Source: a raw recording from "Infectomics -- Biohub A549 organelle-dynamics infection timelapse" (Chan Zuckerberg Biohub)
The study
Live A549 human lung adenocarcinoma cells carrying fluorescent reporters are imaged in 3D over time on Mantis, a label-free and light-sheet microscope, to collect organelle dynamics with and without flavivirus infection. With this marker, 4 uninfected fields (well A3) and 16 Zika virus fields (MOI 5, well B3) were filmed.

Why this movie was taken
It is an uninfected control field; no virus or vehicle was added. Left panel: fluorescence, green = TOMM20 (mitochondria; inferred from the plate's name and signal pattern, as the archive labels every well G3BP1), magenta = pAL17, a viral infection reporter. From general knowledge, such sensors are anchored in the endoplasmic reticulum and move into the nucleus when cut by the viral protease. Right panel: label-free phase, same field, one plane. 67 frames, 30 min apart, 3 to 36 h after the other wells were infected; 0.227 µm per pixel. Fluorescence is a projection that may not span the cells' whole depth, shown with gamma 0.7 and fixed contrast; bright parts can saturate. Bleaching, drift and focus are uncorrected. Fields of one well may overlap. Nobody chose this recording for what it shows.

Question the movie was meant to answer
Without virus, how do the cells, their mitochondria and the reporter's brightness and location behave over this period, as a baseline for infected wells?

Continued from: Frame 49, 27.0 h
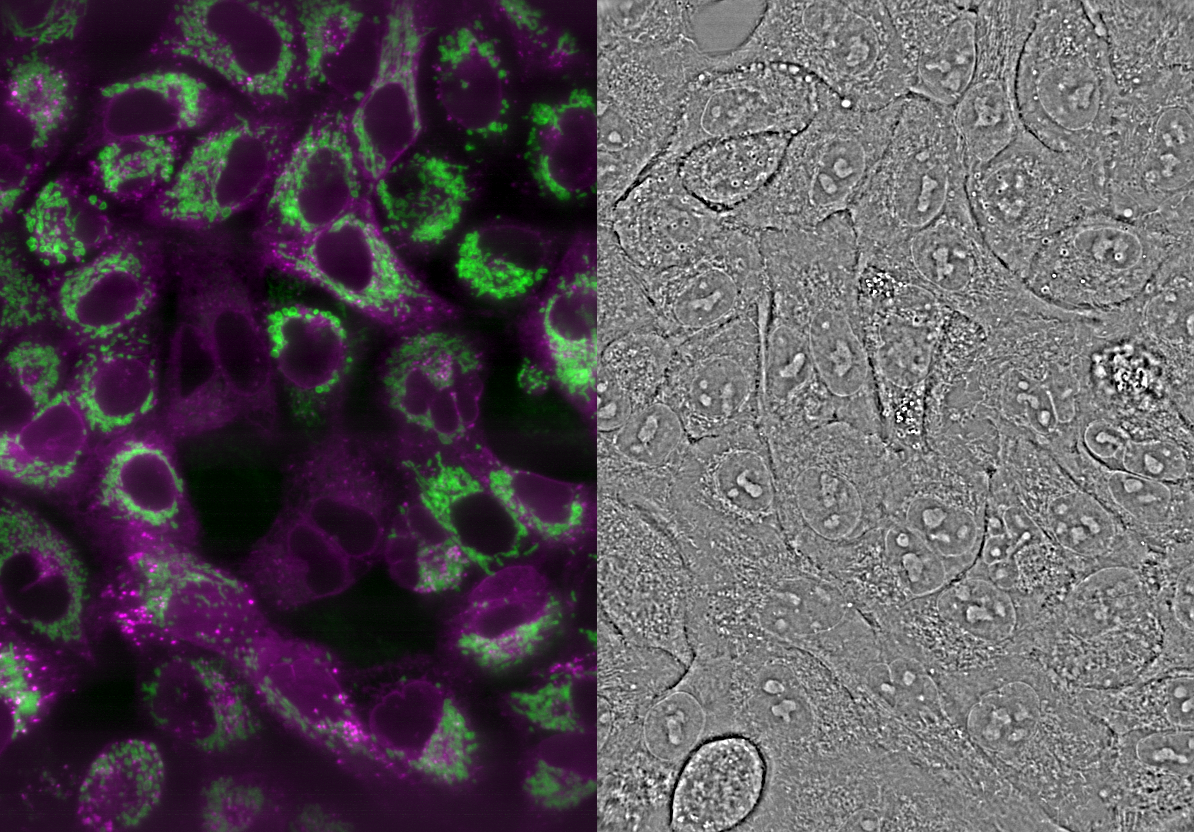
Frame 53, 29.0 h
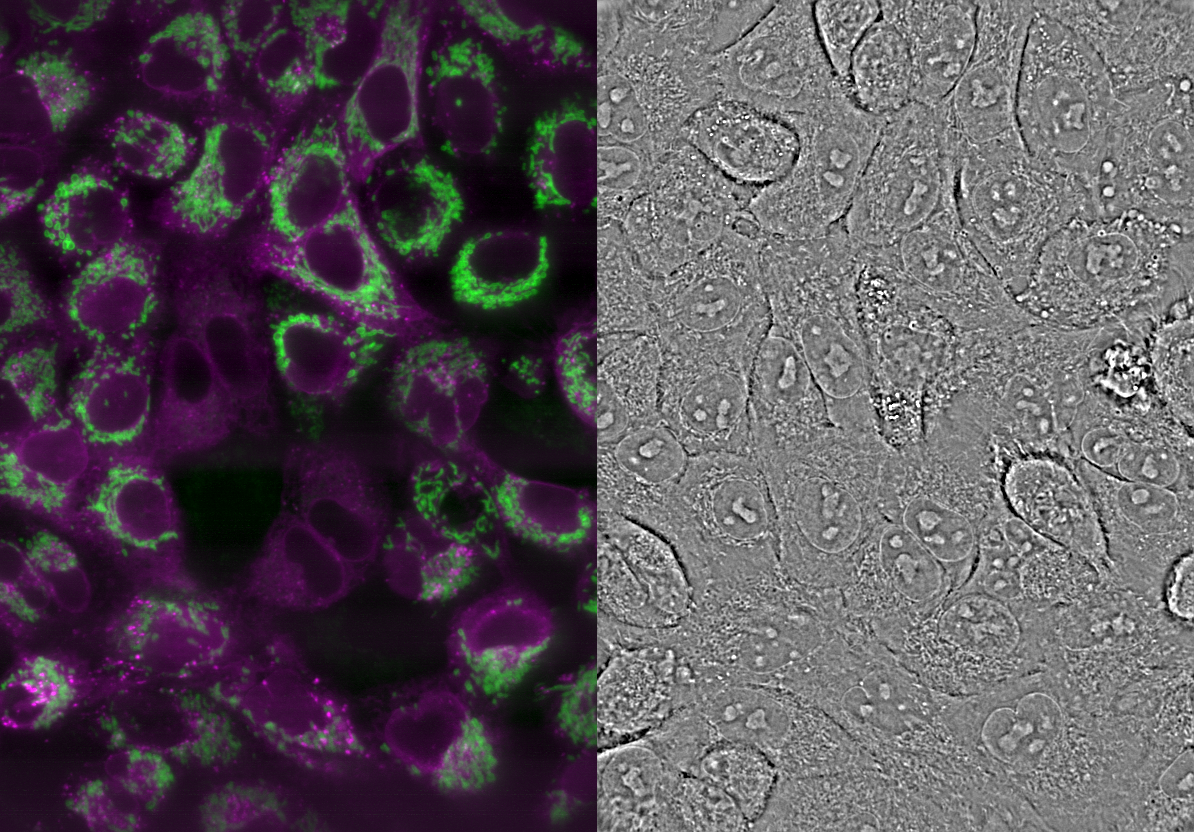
Mitosis resumes after the quiet period, so packing has not stopped the cycle. The lower-left oval cell rounds by 27.5 h and is two daughters by 28 h, confirming its suspected mitosis. The large left-edge cell goes from flat at 27 h to round at 27.5 h to a blebbing pair at 28 h, whose daughters are flattening by 29 h. A cell at the upper edge is round at 28 h and cleaved by 28.5 h. Two cells at the right edge also round by 28.5 h, without visible cleavage yet. The upper gap, the last cell-free space, closes by 28 h.

The mitochondria-rich cell with a dark nucleus stays spread until 28.5 h. By 29 h it has contracted, with retraction fibres and mitochondria scattered into separate short tubules, so it is probably entering mitosis.

The left-edge daughters' nuclei appear modestly pAL17-filled, although their mother's nucleus held less than half the cytoplasmic signal before division. The difference is small and residual thickness may contribute, so filling looks graded between cells rather than all-or-none. The arc-mitochondria cell regains some tubules beside its rings, suggesting partly reversible swelling. Nondividing nuclei show no collective pAL17 rise.

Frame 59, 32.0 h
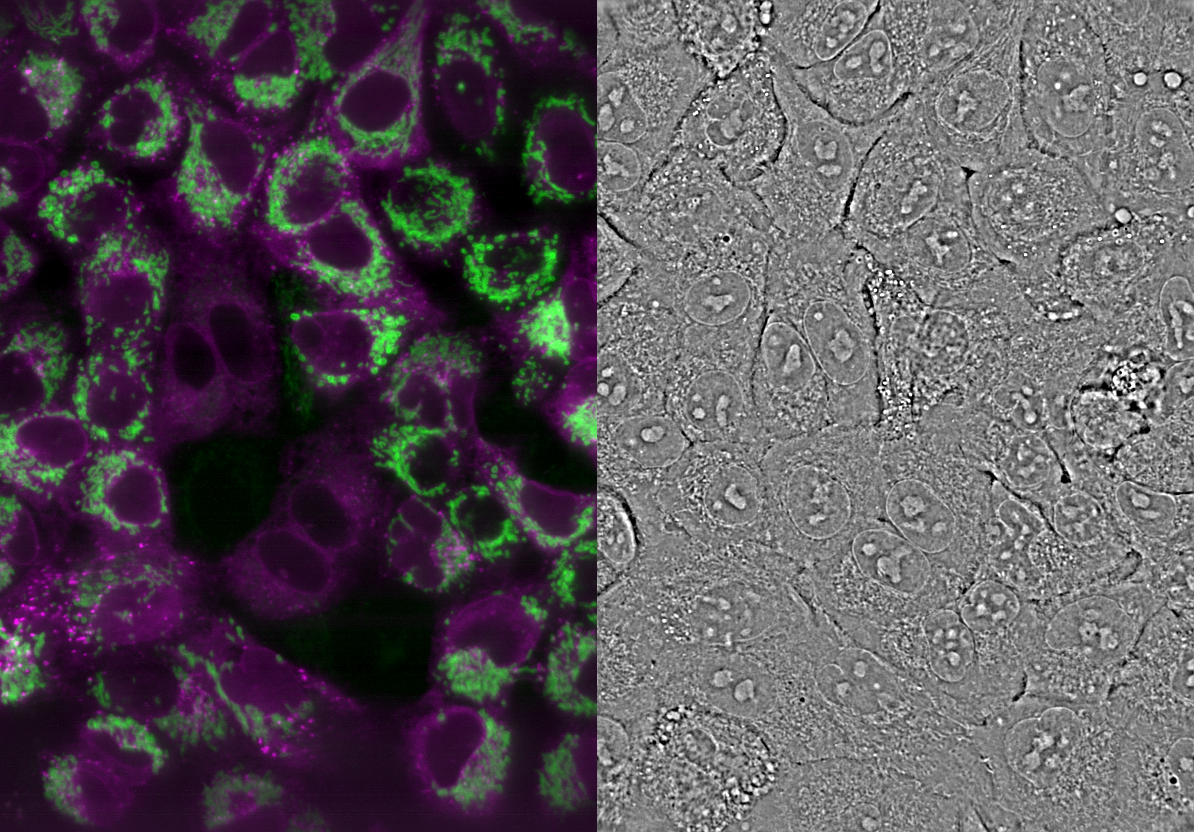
The uninfected sheet keeps dividing. The mitochondria-rich cell contracts further into a granular, blebbing body by 29.5 h, and by 30.5 h two daughters have mitochondria around their nuclei, confirming mitosis. These nuclei still exclude pAL17 at 32 h, like their mother's, again suggesting that nuclear filling needs a cell-specific soluble pool. The nearly unlabelled cell below moves fast: flat at 29 h, contracted at 29.5 h, a blebbing pair at 30 h. Both pairs have flattened with nucleoli by 32 h, and the upper-edge daughters also spread, so adhesions probably re-form within about two hours even in this packed layer.

A second nearly unlabelled cell, beneath the right-edge vesicular cell, draws in at 31 h with a striped central band in phase, probably its chromosome plate. It is round at 31.5 h and two bodies by 32 h. The vesicular cluster rides on its surface without dividing or spreading.

The arc-mitochondria cell's partial recovery did not last: its mitochondria shift mostly to one side of the nucleus and form swollen spheres and rings again. A neighbour's dense mitochondrial crescent breaks into scattered fragments as its borders draw in; this could be stress or early mitosis. Nondividing nuclei show no collective pAL17 rise.

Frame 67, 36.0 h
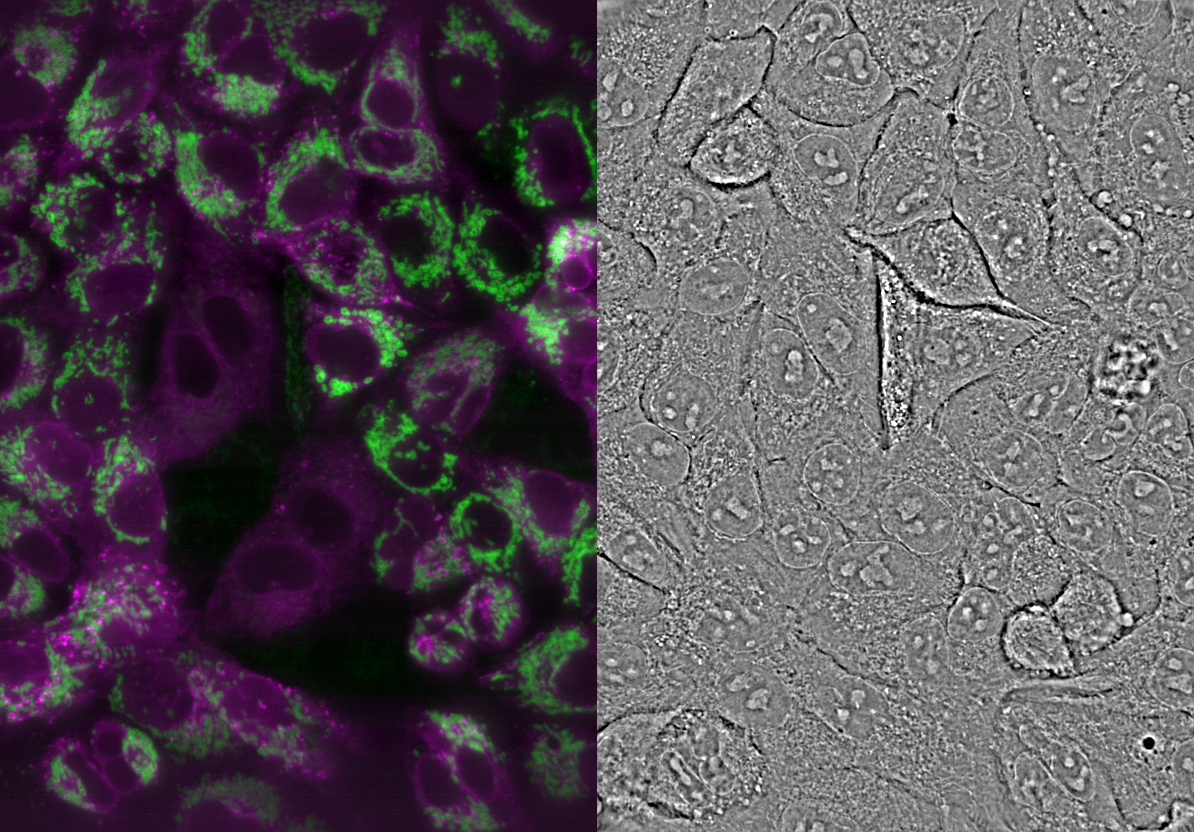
The uninfected sheet is still proliferating at the end. Three cells flat at 32.5 h divide: by 33.5 h a nearly unlabelled cell beside the weakly labelled pairs, whose chromosome plate shows in phase at 33 h, and a lower-right cell are paired daughters, while a cell at the upper edge rounds, cleaving by 34 h. That cell's nucleus excluded pAL17, and its daughters' nuclei are also dark by 36 h, fitting a cell-specific soluble pool. Another lower-right cell rounds by 35.5 h and splits by 36 h. Above the arc-mitochondria cell, a neighbour contracts between 35.5 and 36 h as mitochondria spread across its formerly dark nuclear area, probably entering mitosis. An upper-left cell stays compact from about 34 h without dividing, so contraction alone does not mark mitosis.

The neighbour suspected of stress or early mitosis keeps fragmented mitochondria around a distinct nucleus, which argues against mitosis. The arc-mitochondria cell keeps swollen rings. A compact cell with bright pAL17 appears at the right edge, but nondividing nuclei show no collective rise: the baseline includes individual bright cells, not a coordinated shift.

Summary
A549 cells adhere, crawl and divide, and TOMM20-marked mitochondria and pAL17 are rearranged by those activities. At 3 h the cells formed a loose sheet, about 15% of it cell-free. Many divided between 4 and 19.5 h: cells retracted, rounded on retraction fibres, dispersed their mitochondria and cleaved, often within an hour. Daughters gathered mitochondria around re-formed nuclei and usually flattened within about two hours, though some sisters lagged. No division was clear from about 19.5 to 27 h. Division resumed by 28 h, when the last gap closed, and continued to 36 h, so packing had not stopped the cycle. Between divisions, mitochondria shifted between caps, polar clusters and perinuclear rings, mostly staying tubular, though some cells developed fragments or swollen spheres. pAL17 varied widely between cells. Filled nuclei emptied at mitosis and often refilled, probably by re-import of a soluble pool.

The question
Largely, for this field. Without virus, the cells proliferate and fill the field, with little convincing death: one vesicle-laden cell at the right edge persists throughout, its fate unclear. TOMM20 shows no collective network collapse or overall dimming, but fragmentation occurs at mitosis and in individual interphase cells. pAL17's brightest 1% falls to about 55% of its starting level by 36 h, and to about half in two other control fields, while the median rises as cells cover the gaps; bleaching, spreading and reporter loss cannot be separated. There is no coordinated nuclear shift. In nuclei sampled at four times, the signal was usually 0.2 to 0.8 of the surrounding cytoplasm (median about 0.6 at 3 h, 0.4 at 36 h). One young daughter exceeded its cytoplasm, up to 1.3-fold, between about 8 and 10 h, then declined. In one infected field at 36 h, most of the visibly filled nuclei sampled were 1.4 to 3.7 times their surroundings. A hazy nucleus is therefore a poor infection criterion; a lasting nuclear excess in a nondividing cell is better. One well cannot show variation between wells.

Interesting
1. Nuclear pAL17 filling seems largely cell-specific but graded. The weakly labelled central daughters still exclude it at 22.5 h (0.15 or less), whereas the left daughters of a filled mother hold about 0.7. The right-edge daughter's rise and fall after mitosis suggests a soluble pool that is imported, then lost. Free reporter or background cleavage could supply it. Confidence is moderate. Test with cleavage-resistant pAL17, single-plane imaging with ER and nuclear markers, and blots.

2. One cell's mitochondria become beads and rings by 20.5 to 22.5 h, partly recover at 29 h, then swell again through 36 h. This may be light, calcium or respiratory stress; loss of membrane potential makes similar shapes elsewhere [PMC5762872]. I am confident of the shapes, not the cause. Test by varying light dose while measuring membrane potential and calcium.

3. The left cell that looked binucleate at 3 h gave two cells that divided separately, the upper by 16.5 h and the lower by 19.5 h, each into two daughters. They were probably tightly pressed cells, perhaps sisters, from the start, because nuclei in one cytoplasm generally enter mitosis together. Confidence is moderate to high that they were separate by 15 h. Test with membrane and midbody markers and lineage tracking.

